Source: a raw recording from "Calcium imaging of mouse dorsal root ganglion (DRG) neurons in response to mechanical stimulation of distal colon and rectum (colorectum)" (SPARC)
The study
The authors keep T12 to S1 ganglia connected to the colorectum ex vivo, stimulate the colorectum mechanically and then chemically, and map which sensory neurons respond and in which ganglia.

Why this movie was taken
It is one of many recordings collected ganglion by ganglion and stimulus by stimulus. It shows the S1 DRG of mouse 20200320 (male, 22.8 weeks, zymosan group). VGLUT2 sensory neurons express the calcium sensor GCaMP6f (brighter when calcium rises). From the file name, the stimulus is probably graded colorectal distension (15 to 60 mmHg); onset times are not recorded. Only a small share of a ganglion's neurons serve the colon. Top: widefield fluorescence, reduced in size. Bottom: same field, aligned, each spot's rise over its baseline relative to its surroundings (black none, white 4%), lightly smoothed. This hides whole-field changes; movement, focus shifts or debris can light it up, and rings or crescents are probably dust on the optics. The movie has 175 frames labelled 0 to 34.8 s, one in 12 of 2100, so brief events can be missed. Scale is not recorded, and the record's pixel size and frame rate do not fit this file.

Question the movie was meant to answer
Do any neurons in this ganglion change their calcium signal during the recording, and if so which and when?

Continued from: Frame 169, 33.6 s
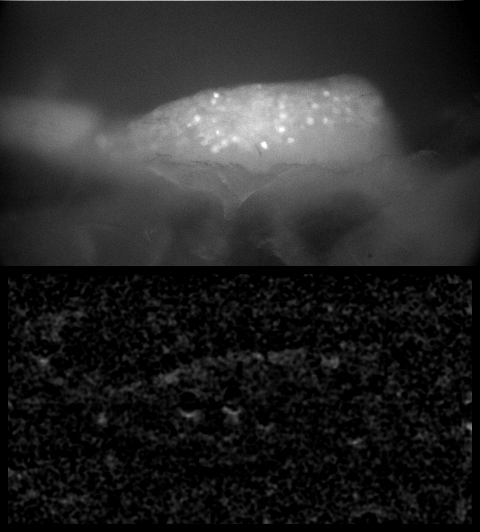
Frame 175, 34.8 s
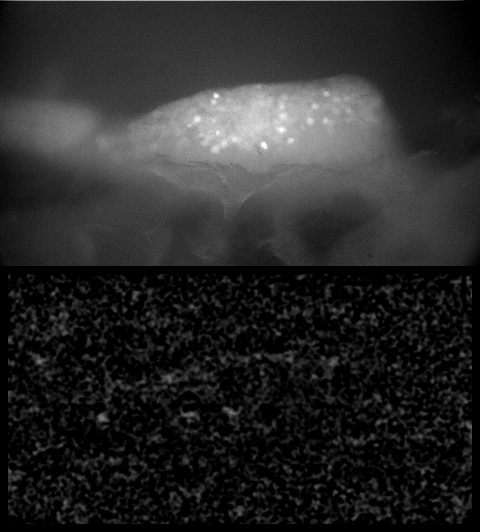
A presumed neuron near the narrow end is active as the recording closes, while the clearly visible somata stay steady. The patch there, already raised at 33.6 s, climbs further to almost 4% above its usual level by 34.4 s and is still raised at 34.8 s. Repeated rises with little fall between them would be expected if spikes arrive faster than the calcium signal decays. The tissue barely moves, and the patch was dark in the same place about two seconds earlier, so settling does not explain it. It lies against a blurred round body toward the nerve or root and is as wide as a soma, so it is probably a cell below the focal plane. Drifting debris is less likely, because the patch keeps returning to one point on the tissue.

Somata and connective tissue hold their places, so no fifth pull appears in the more than five seconds since the last recoil. The crescents and upper-margin band look weaker at 34.8 s amid stronger noise, probably because less averaging is possible at the end of the recording.

Across the movie, one presumed neuron brightens on and off without following the pulls, and no soma responds identifiably to them. Weak, brief or out-of-focus responses, including beneath dust marks, remain possible.

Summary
Colorectal sensory neurons in the S1 ganglion should convert stretch at their gut endings into spikes. When spikes reach the soma, calcium enters and GCaMP6f brightens. Here a few dozen somata glow steadily from 0 to 34.8 s. One soma-sized patch near the narrow end instead brightens by 2-4% again and again, often rising within a few tenths of a second and fading over about a second.

The largest change is mechanical. The whole ganglion and neighbouring tissue are pulled toward the upper-margin side from about 4.6, 11.2, 17.5 and 24.0 s, and recoil near 9.4, 16.0, 22.4 and 29.0 s. The tissue then rests to the end.

There are four pulls, each held just under five seconds and growing from about one soma width to more than five. That matches the four 5 s pressure steps used in a similar preparation [PMC6513768]. A second recording of this ganglion labelled as distension repeats the four pulls at nearly the same sizes, whereas its two shear recordings do not. Graded distension tugging on attached tissue is therefore the likeliest source, although there is no pressure record.

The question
Probably one cell changes its calcium. The narrow-end patch brightens near 2.2, 10.6, 14.8, 26.9, 30.0 and 33.2-34.8 s. The first event precedes any pull, and others fall during holds and during rests, so this looks like ongoing firing, not a response to distension. The same spot also flickers in the three other recordings of this ganglion that I compared, including one in which the tissue is almost still. The patch is out of focus, so its identity as a neuron is inferred.

No soma is identifiable as a distension responder. At rest, a brief rise of 2% or more in a focused soma should have shown; during the largest pull, shading and focus changes of about 4% could hide one. The centres of the brightest somata are at the top of the recorded range, so a further rise there would not show. The crescents that become paired bright and dark patches at 24.2 s, with copies outside the ganglion, are fixed dust. Few responders are expected here: in earlier work S1 held only 8.3% of recorded colorectal afferents, and L6 about 91% [PMC6513768].

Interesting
1. The pulls may record the stimulus. Growing displacement with quick starts, slow creep and abrupt recoil suggests distension force reaching the ganglion through soft tissue. I am confident of the pattern and fairly confident of the cause. Synchronised pressure recording, and distension after detaching the gut from the nerves, would test it.

2. A cell near the narrow end may be spontaneously active. In inflamed mice, spontaneous calcium transients in ganglion neurons can be silenced by lidocaine on the nerve, which places their origin in the periphery [PMC11017743]. Whether zymosan treatment, dissection damage or normal firing explains this cell is a guess. Refocusing on it, then blocking the nerve, would show whether it is a neuron and where its spikes begin.

3. Somata carried more than five widths show no detectable calcium rise. Cultured DRG somata can respond to direct indentation [PMC2922334], but here the cells keep their spacing, so they are probably moved with little local strain. Confidence is low, because dust and motion limit detection. Moving the ganglion by known amounts without distension, then stretching it, with a calcium-insensitive reference label, would test this.

